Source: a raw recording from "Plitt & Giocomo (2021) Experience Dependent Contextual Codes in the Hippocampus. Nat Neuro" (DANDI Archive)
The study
Head-fixed mice ran virtual linear tracks whose appearance could be blended between two extremes (morph 0 and 1), during two-photon imaging of hippocampal CA1 through an implanted cannula. The study asks how prior experience shapes CA1 representation of position and context.

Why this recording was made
One of many sessions; the clip was not chosen for its content and may be uneventful. Awake male mouse F2 (CaMKII-cre hemizygous) is from the frequent morph group, which saw all morphs equally often. GCaMP6f (AAV1-CAG-FLEX) in excitatory neurons of the pyramidal layer brightens as calcium rises with firing. Left: fluorescence. Right: rise above each pixel's clip median, divided by local noise; fine speckle is noise. The clip runs 0-44.95 s, 140 frames, each averaging 5 raw frames (15.46 frames/s), binned, rigidly aligned and smoothed over neighbouring frames, so fast events blur. Scale not recorded; no bleaching correction. Laps: 6 (morph 0) until 1.0 s; 7 (0.25) 2.8-12.9 s; 8 (0) 24.3-37.0 s; 9 (0) from 38.9 s. Reward: 31.0 s (270 cm). Licking: 7.8-8.9, 28.7-32.9, 42.6-44.5 s. Running is slowest around 30 s.

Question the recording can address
Which cells are active, when, and does activity relate to position, morph, running or reward?

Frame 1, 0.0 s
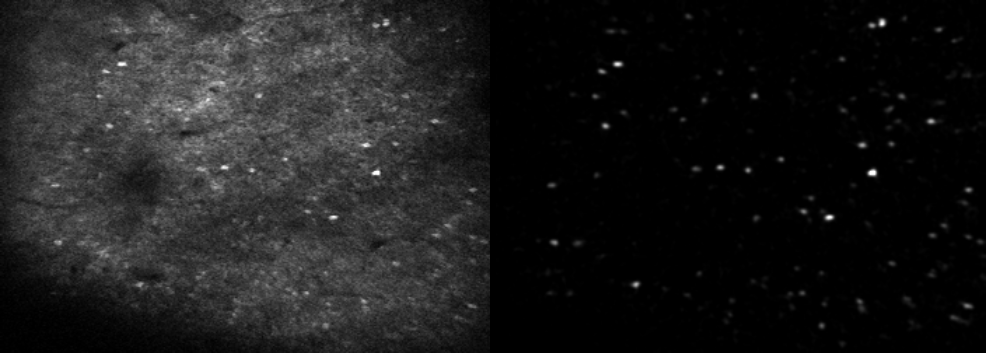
CA1 pyramidal cells, packed in a thin sheet, combine input from CA3 and entorhinal cortex with local inhibition, so that at any moment only a small fraction fire. In other recordings, many act as place cells: each fires in one stretch of a track, neighbours often prefer unrelated places, and some change their firing when the surroundings change. Each spike burst lets calcium into the soma, where GCaMP6f binds it and brightens within a few hundred milliseconds or less, then fades more slowly, so brightness reports recent firing rather than single spikes. This mouse has seen all morphs equally often, and the coming laps (morph 0.25, then 0) let us ask whether the active set follows position, context, running or reward.

Now, as lap 6 finishes, CA1 is in a sparse active state: a few dozen scattered somata rise above their own medians, a handful strongly, including two in the close-up, while most of the labelled layer stays at its dim resting level. The active cells are interspersed among silent ones rather than grouped, as expected of a distributed code. Some are probably place cells with fields near the track's end, but one frame cannot separate that from running or from calcium left over from earlier firing. The dark patches and lines are probably blood vessels or gaps in labelling.

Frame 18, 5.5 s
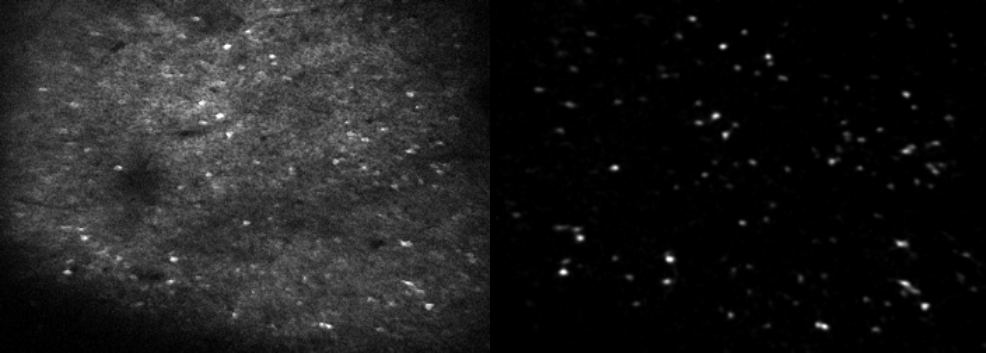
CA1 has handed activity from one sparse set of pyramidal cells to another as lap 6 ended and lap 7 (morph 0.25) began. The strongest cell of the first frame stayed bright for about a second and was almost at rest by 2.6 s. Another began rising between laps, stayed bright into the start of lap 7, then dimmed by 4.5 s, as a different neighbour peaked. Such staggered bouts, a second or two long, fit cells firing briefly in turn, with GCaMP6f decay stretching each one. The active set also grew, from about 20 clearly active somata at first to about 34 at 1.9 s, between laps, before settling near 30.

This is what place cells with successive fields would produce, but the change of lap or morph could also contribute, and one pass cannot show repeatability. A change of running state is less likely, because the mouse ran steadily at about 52-61 cm/s. At 3.6 s a loose patch of neighbouring somata was active together, so firing is not always evenly scattered; chance overlap could explain this. A thin signal joining bright spots at 1.9-2.6 s is probably a neurite lying in the plane.

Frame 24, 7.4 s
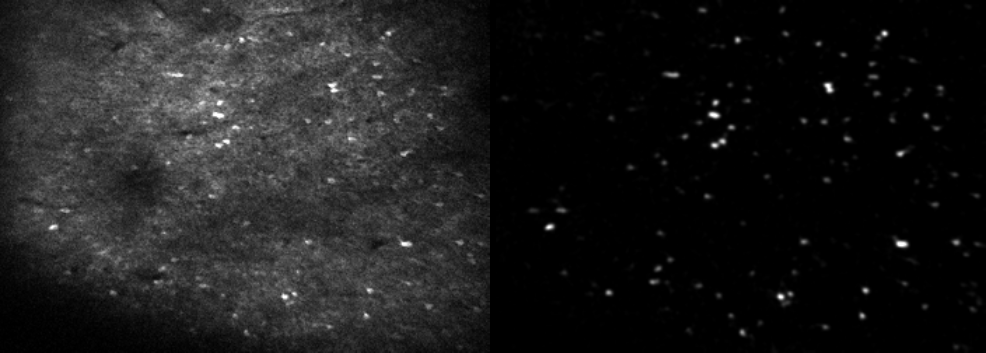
CA1 keeps passing activity between cells within lap 7, so this turnover does not need a change of lap or morph, which weakens those explanations for a sequence. Several somata bright at 5.5 s decline over about a second. Others rise and fall in between: one in the close-up peaks near 6.5 s and is dim by 7.4 s. An adjoining pair, hardly visible at 6.5 s, climbs from 6.8 s and is still bright at 7.4 s.

Bout lengths differ. One soma stays strongly active from about 6.1 to 7.4 s, too long for a single brief burst, so it probably keeps firing, as in a wider place field. Another spot dims by 6.1 s, then brightens again; either one cell fired twice or a touching neighbour took over.

Advancing position is a plausible driver, but running speed or elapsed time could also contribute. The newest cells rise before licking starts at 7.8 s, so licking itself did not trigger them, though anticipation might.

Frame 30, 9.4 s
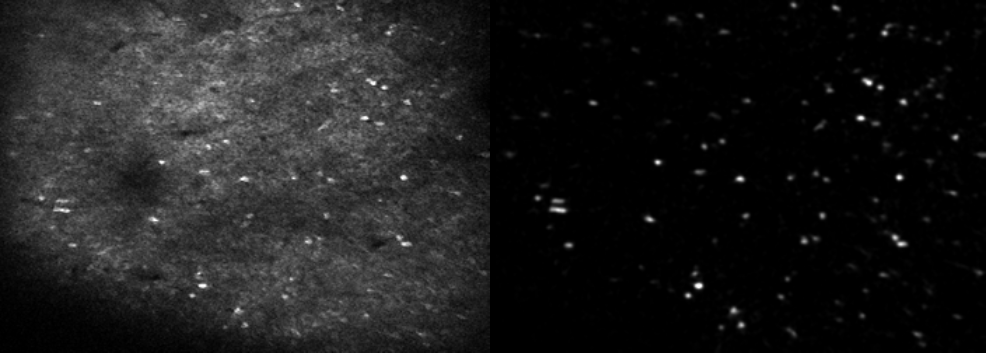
CA1 turns over most of its active set again while the mouse licks (7.8-8.9 s) and just afterward, with no reward given. The clearest handover is among three closely spaced somata in the close-up: one is strong at 7.4 s, its neighbour peaks around 7.8-8.1 s, and a third, barely visible at first, peaks near 8.7 s before all fade by 9.4 s. Close neighbours therefore fire at different moments, arguing against one local input driving them together.

Cells keep joining throughout, some during licking and others just after it ends, including one that is faint at 8.7 s and bright by 9.4 s. No common onset marks the licking, so it does not drive the population as a whole, though individual lick-related cells remain possible; successive place fields are still the likelier source. Another soma peaks near 8.1 s, dips, then is brighter at 9.4 s, suggesting a second burst. An elongated signal from 8.7 s is probably a neurite, though residual tissue motion could contribute.

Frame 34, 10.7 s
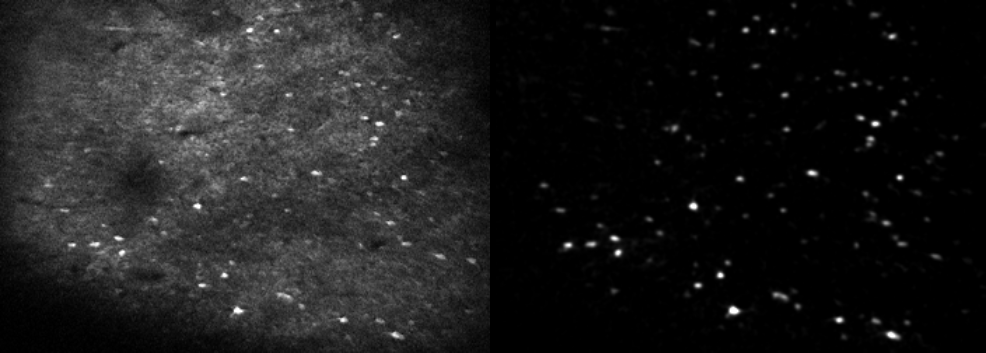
CA1 keeps replacing its active cells after licking has stopped, as the mouse nears the end of lap 7. Several somata bright at 9.4 s fade smoothly over about a second, as expected when firing stops and GCaMP6f slowly releases calcium. Meanwhile one soma, barely visible at 9.7 s, climbs to become among the strongest by 10.7 s. These newcomers rise about a second after the last lick, with no reward, so successive place fields remain the likelier cause, though running or elapsed time could contribute.

Three neighbouring somata, almost silent at 10.0 s, rise together by 10.7 s beside a fourth already active since about 9.7 s. This tempers the 9.4 s note: neighbours often fire in turn, but some do fire together. Chance overlap of fields could explain it, as could shared input; a single pass cannot tell. Elsewhere, one soma climbs by 9.7 s and stays bright through 10.7 s, so it is probably still firing.

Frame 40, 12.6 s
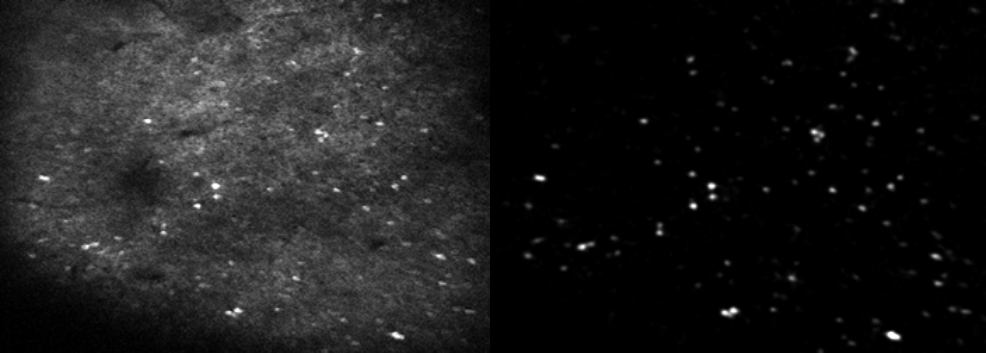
CA1 keeps handing activity between cells through the last two seconds of lap 7, with no licking or reward, so the turnover continues without either. In the close-up, one soma is strong until 11.0 s and fades steadily, while a nearby cell, first faint at 11.3 s, peaks around 12.0 s and then declines. Elsewhere one soma rises by 12.0 s and an adjoining one follows about 0.3-0.6 s later, so both are bright at 12.6 s. A tight trio also fills in one member after another. Such staggered but overlapping bouts fit neighbours with slightly offset fields, blurred together by GCaMP6f decay.

The neighbouring group active at 10.7 s fades unevenly, one member dimming by 11.3 s while others linger, which weakens a lasting shared drive. By contrast, one soma near the field's edge stays strong throughout, so it probably keeps firing. A faint branched signal at 12.0-12.3 s is probably a dendrite in the plane. Whether these end-of-track cells return at the end of lap 8 would help separate position from elapsed time.

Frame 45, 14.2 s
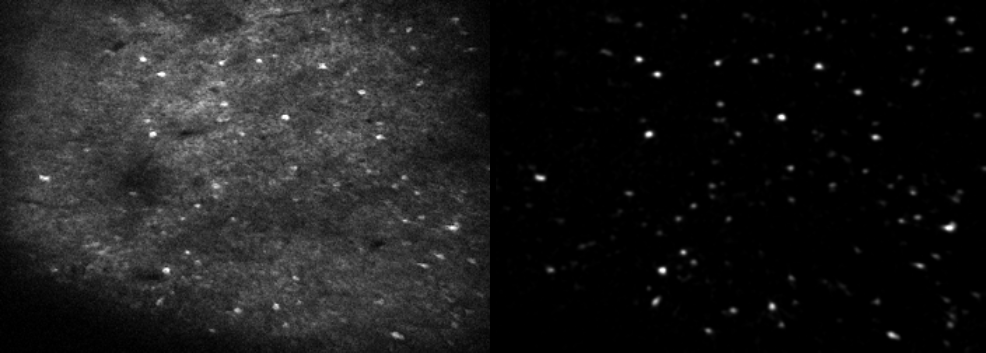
CA1 keeps turning over after lap 7 ends at 12.9 s, replacing most of its end-of-track cells with a new set while no lap is running. The three brightest neighbours in the middle of the close-up, strong at 12.6 s, fade steadily to faint traces by 14.2 s, consistent with their firing stopping and GCaMP6f releasing calcium. An intermediate cell peaks around 13.3-13.6 s and then dims. Many widely scattered somata rise between 13.6 and 14.2 s, including two in the close-up that go from faint to among the brightest.

Advancing track position therefore cannot be the only driver, which tempers the earlier place-field reading. The newcomers could reflect the end of the lap, what the mouse sees between laps, running or elapsed time. Their spread-out onsets, about 0.4-1.3 s after the lap ended, look less like one synchronous event. One soma across the layer dims by about 13.3-13.6 s and brightens again by 14.2 s, probably firing a second burst. The gap after lap 8 could show whether these cells return.

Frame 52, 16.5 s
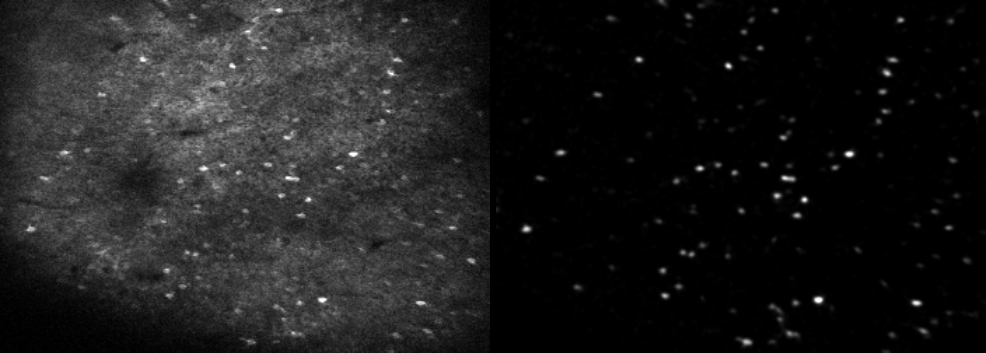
CA1 keeps passing activity between cells well into the gap between laps, so the newcomers at 14.2 s were not just one brief response to the lap ending. Most of the cells strongest then fade over about 1-2 s. In the close-up, one soma is bright until 14.9 s, a neighbour rises as it fades, and a third, faint at 14.9 s, is strong from 15.5 to 16.5 s and so probably still firing. Two touching somata, the first active by 14.9 s and the second by 15.5 s, then dim together.

With no lap, licking or reward, elapsed time or distance run are plausible drivers; in other work, hippocampal cells can fire in sequence along either. Whatever the mouse sees in the gap could also contribute.

By 16.5 s a loose row of neighbouring somata brightens nearly together, another local overlap that chance or shared input could explain. Elsewhere, one soma dims by 15.5 s and then recovers, probably with a second burst.

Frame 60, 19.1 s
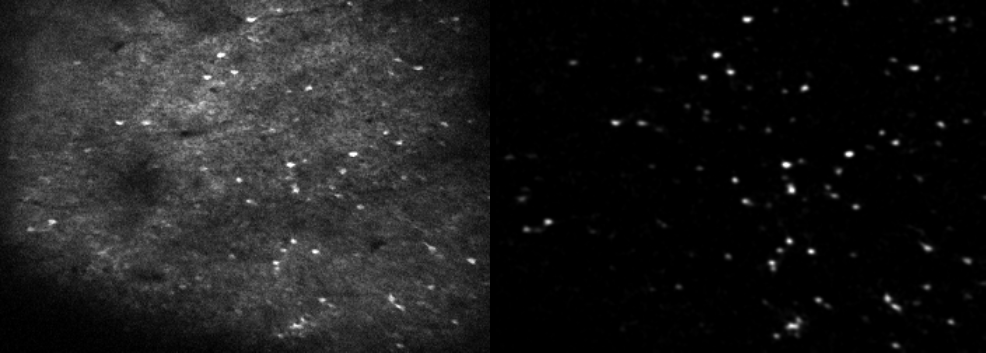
CA1 replaces most of its active cells again, about four to six seconds into the gap between laps, so turnover continues long after the track has ended. The loose row bright at 16.5 s has mostly faded by 17.8 s, so its overlap was brief. In the close-up, two touching somata fade by 17.5 s as a nearby cell becomes strong; another climbs from 17.8 to 18.8 s.

A local group then assembles stepwise: one soma is faintly active at 18.1 s, three neighbours have joined by 18.8 s, and a spot touching the first appears by 19.1 s. Chance overlap or partly shared input could explain this.

Durations differ sharply. One soma stays strong throughout, so it probably keeps firing, whereas another dims gradually over more than two seconds, slower than most, probably because its firing tapers. Without lap, licking or reward, time, running or gap visuals remain possible drivers. Elongated signals by 19.1 s are probably neurites.

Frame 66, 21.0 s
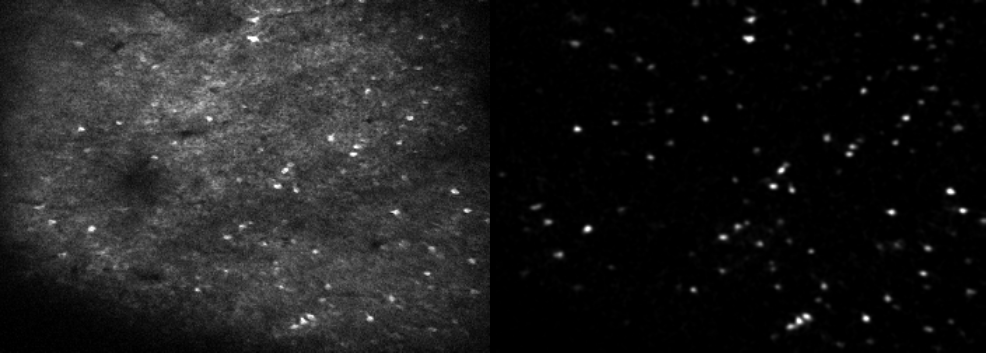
CA1 keeps replacing its active cells six to eight seconds into the gap between laps, with staggered onsets rather than one shared event. In the close-up, one soma fades from about 19.7 s while the cell touching it appears near 20.4 s and is strong by 21.0 s. Similarly, a long soma declines as its neighbour, faint at 19.4 s, becomes bright by 20.0 s. Other somata join at separate times, one by 20.0 s and two more by 20.4-20.7 s.

Close neighbours can also share timing: three somata on the opposite side of the layer fade together within about a second, and a compact cluster stays active throughout while a spot at its end strengthens. Chance overlap or partly shared input could explain both.

The newcomers mostly stay bright to 21.0 s, so they are probably still firing. Without lap, licking or reward, elapsed time, running and gap visuals remain candidates. Faint branched signals are probably dendrites.

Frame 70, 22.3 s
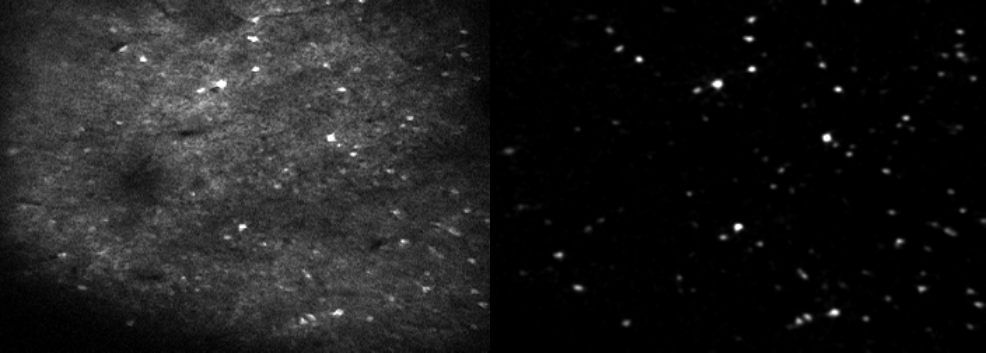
CA1 hands activity to another set about eight to nine seconds into the gap, two seconds before lap 8, so turnover still needs no lap, licking or reward. In the close-up, three central somata fade together over about a second, probably as firing stops and calcium clears. Meanwhile a nearby soma, moderate at 21.0 s, is very strong by 21.7 s and stays so; another rises by 21.3 s and outlasts its neighbour, which peaks about then and dims.

A further group starts later: one soma is barely visible at 21.3 s and intense by 22.0 s, as two neighbours also brighten. Faint processes around it are probably its dendrites. Overlapping drive or chance could explain this grouping.

Elsewhere, the compact cluster dims as an adjacent soma becomes strong only by 22.3 s. These staggered onsets argue against one shared trigger; time, running and gap visuals remain candidates. The brightest newcomers are probably bursting repeatedly, but expression differences prevent comparing firing rates between cells.

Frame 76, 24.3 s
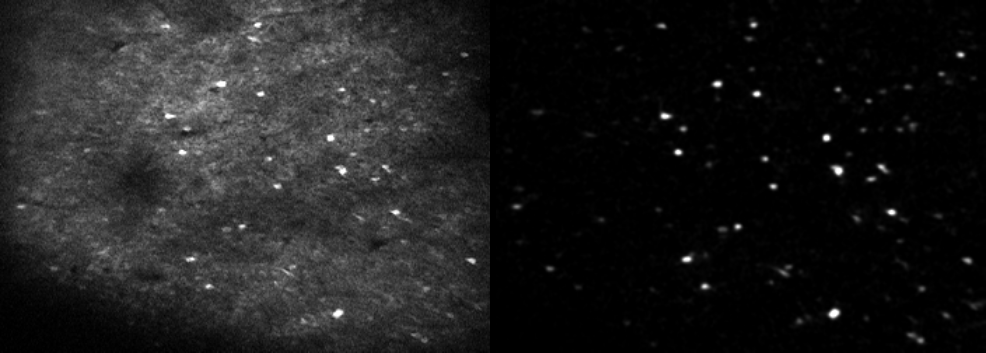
CA1 recruits another set of cells in the last two seconds before lap 8, so these cells cannot be responding to the lap's start at 24.3 s. In the close-up, a central soma brightens from 22.6 s and a nearby one follows. The first peaks around 23.3-23.6 s, the second around 23.6-23.9 s, and both are fading by 24.3 s. A soma to one side is strong by 23.3 s, and a touching spot, probably a second cell, appears by 23.9 s. On the opposite side, several somata start faintly at 23.3-23.6 s and are bright by 24.3 s. Most rises begin too early for frame smoothing to explain.

The strongest earlier somata dim only gradually over the two seconds, so their firing probably tapers rather than stopping at once. The soma beside the fading compact cluster stays intense throughout and is probably still firing.

Elapsed time, running and gap visuals remain candidates, joined by anticipation of the next lap. Cells still bright now may carry leftover calcium into lap 8, so its first second should be read cautiously.

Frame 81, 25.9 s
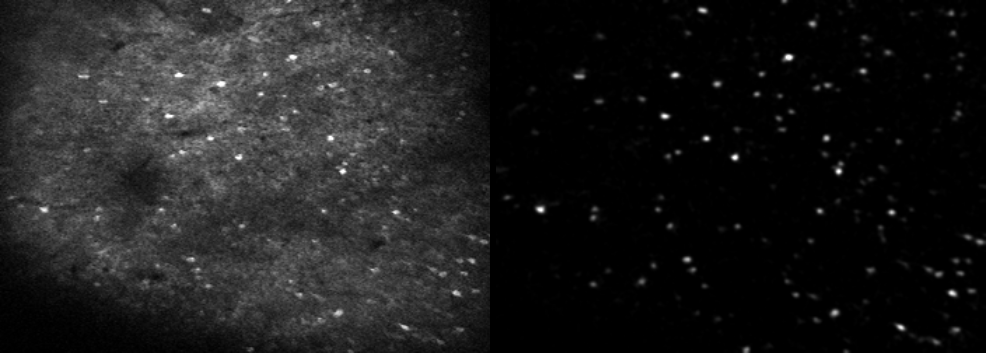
CA1 recruits a new set of cells in the first 1.6 s of lap 8, while much of the gap's activity dies away. Most somata strongest at 24.3 s, including the central one and the bright pair in the close-up, only dim, which supports the caution that their early-lap signal is largely calcium left from firing before the lap.

The newcomers rise in steps, mostly 0.6-1.5 s after the lap began. In the close-up, one soma climbs from 24.9 s and is strongest by 25.5-25.9 s, while a nearby cell peaks around 25.2 s and is already fading. Another is first seen at 25.2 s and strong from 25.5 s. Across the layer, a soma rises to intense only by 25.9 s.

More somata now seem active, though many weakly. This stagger fits fields near the track's start better than one volley triggered by the scene, but visual onset, running and continued elapsed-time firing remain possible. Lap 9, also morph 0, can test whether these cells return.

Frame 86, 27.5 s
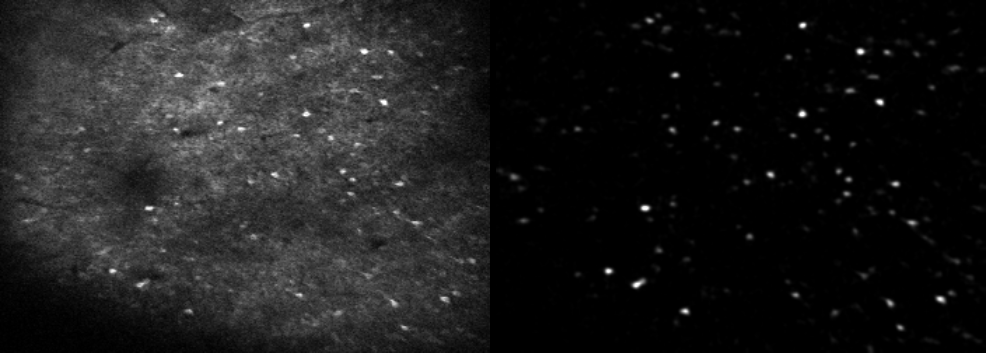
CA1 moves on to another set of cells 1.6-3.2 s into lap 8. Unlike the earliest lap activity, these cells rise from near rest, so leftover gap calcium cannot explain them.

The close-up shows staggered firing among neighbours. One soma peaks around 26.5 s and fades as the cell beside it, faint at that point, becomes strong by 27.2 s. Below a fading soma, three close neighbours join between 26.2 and 26.5 s; one peaks around 26.5 s and the other two around 26.8 s, and all are dimming by 27.5 s. Slightly offset place fields could produce this overlap, as could partly shared input. Two other somata become intense at 26.8 and 27.2 s and stay so, and are probably still firing.

Across the layer, further somata rise between 26.5 and 27.2 s. These onsets precede licking by over a second and reward by several, so neither triggered them; position, running, time and anticipation remain possible. A faint line from 26.5 s is probably a neurite.

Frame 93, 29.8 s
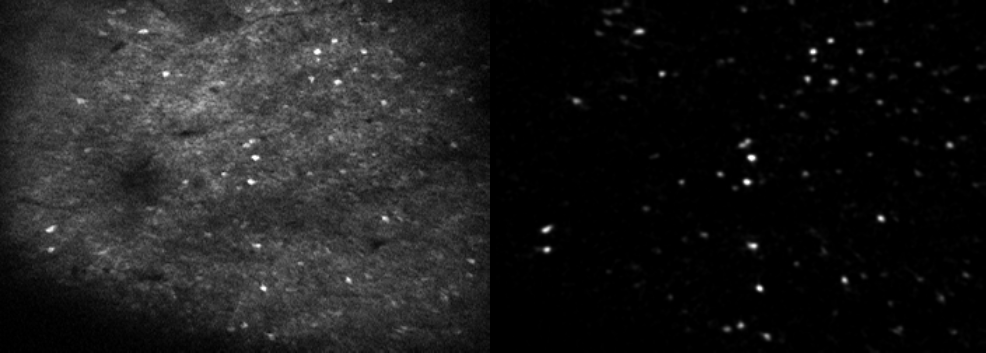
CA1 replaces most of its active set as the mouse approaches reward, slowing and starting to lick at 28.7 s. In the close-up, the somata strongest at 27.5 s fade over 1-1.5 s, while one cell rises from 28.1 s and is intense by 28.5 s, before licking. Another goes from faint at 28.5 s to very strong by 29.1 s, straddling lick onset, and a third rises only from 29.4 s. These staggered rises again argue against licking as a common trigger. All precede reward, so none is a response to it.

Fewer cells, especially weak ones, seem active by 29.8 s. Slower running probably contributes: in other work, CA1 firing often falls with speed, and slower movement brings fewer new fields per second. Those still strong could be place cells near this location or cells anticipating reward.

A close pair brightens together, then one cell dims while its neighbour recovers by 29.8 s, probably with a second burst. Their shared start therefore did not mean lasting shared drive.

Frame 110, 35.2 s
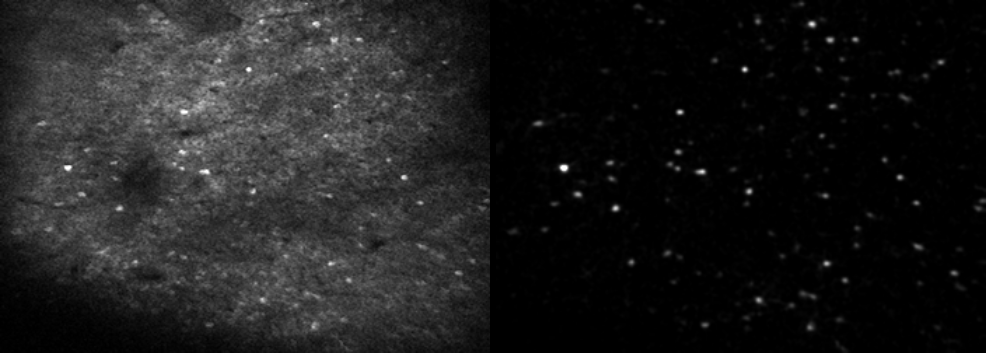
CA1 almost stops recruiting cells about a second after reward, then rebuilds its active set as the mouse leaves the reward zone. Reward at 31.0 s brings no population-wide burst. Several somata do rise between 31.0 and 31.7 s, including a lower one in the close-up that is invisible at 30.7 s, strong by 31.7 s and soon dims, but newcomers stay within their usual range. Any could be reward-related, yet their onsets straddle delivery and this is a single trial. From 32.0 to 32.7 s almost no cell joins, against about six per third of a second normally. Clearly active somata halve from about 28 to 14 as most strong cells of 29.8 s fade.

The mouse was nearly halted, slowest (about 5 cm/s) over 30-32 s, and had moved only from 270 to 284 cm between 32.0 and 34.0 s. A stalled animal enters few new place fields, and calcium clears over the next second, which could explain the thinning; reward consumption or altered inhibition might add to it.

Turnover also slows: two somata stay bright from about 31.7 to 34.3 s, probably in fields occupied for longer. Another soma first shows near 33.0 s, as licking ends, is joined by two neighbours by 34.3 s, and all three dim by 35.2 s as a different soma becomes intense. By then, running fast again, the mouse has many somata active, mostly weakly, so position or resumed running fits.

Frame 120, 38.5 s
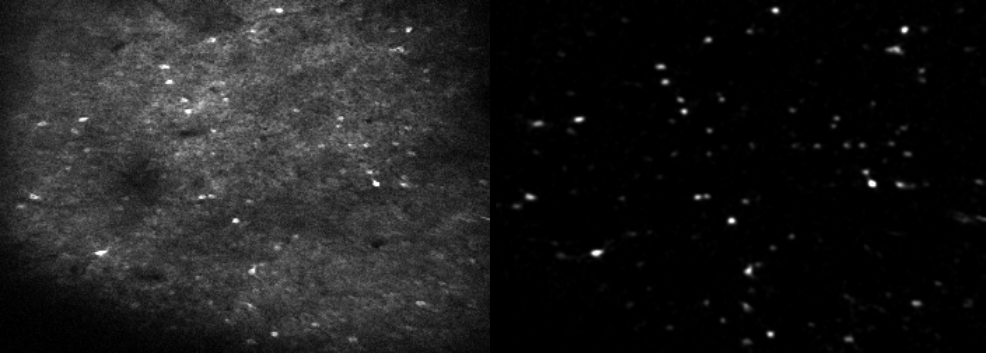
CA1 thins its active set a second time as lap 8 ends, then recruits a new set in the short gap, with no licking or new reward. Clearly active somata fall from about 28 at 35.6 s to 16 at 36.9 s, although the mouse runs at about 55-60 cm/s, and recover to about 27 by 38.5 s. Running speed alone therefore does not set how many cells fire. In the close-up, one soma peaks around 35.9 s and is gone by 36.9 s. Another appears by 36.2 s, is strongest at 36.9 s, then fades, so its peak falls at the end of the track and fits a field there.

After the lap, one soma, absent at 36.9 s, is strong by 37.5 s and still intense at 38.5 s, so it is probably still firing. Two more become strong only between 37.8 and 38.5 s, as do scattered cells across the layer. All precede lap 9 (38.9 s), so its start did not trigger them.

Four of about 25 cells active around the lap's end (36.6-37.5 s) were also active as lap 6, likewise morph 0, ended; chance predicts about one. Only one end-of-lap-7 (morph 0.25) cell recurs, no more than chance. End-of-track fields could do this, but so could a lap-end signal, and a few cells on one pair of laps are weak evidence. Cells recruited just after lap 7 recur in this gap no more than chance predicts.

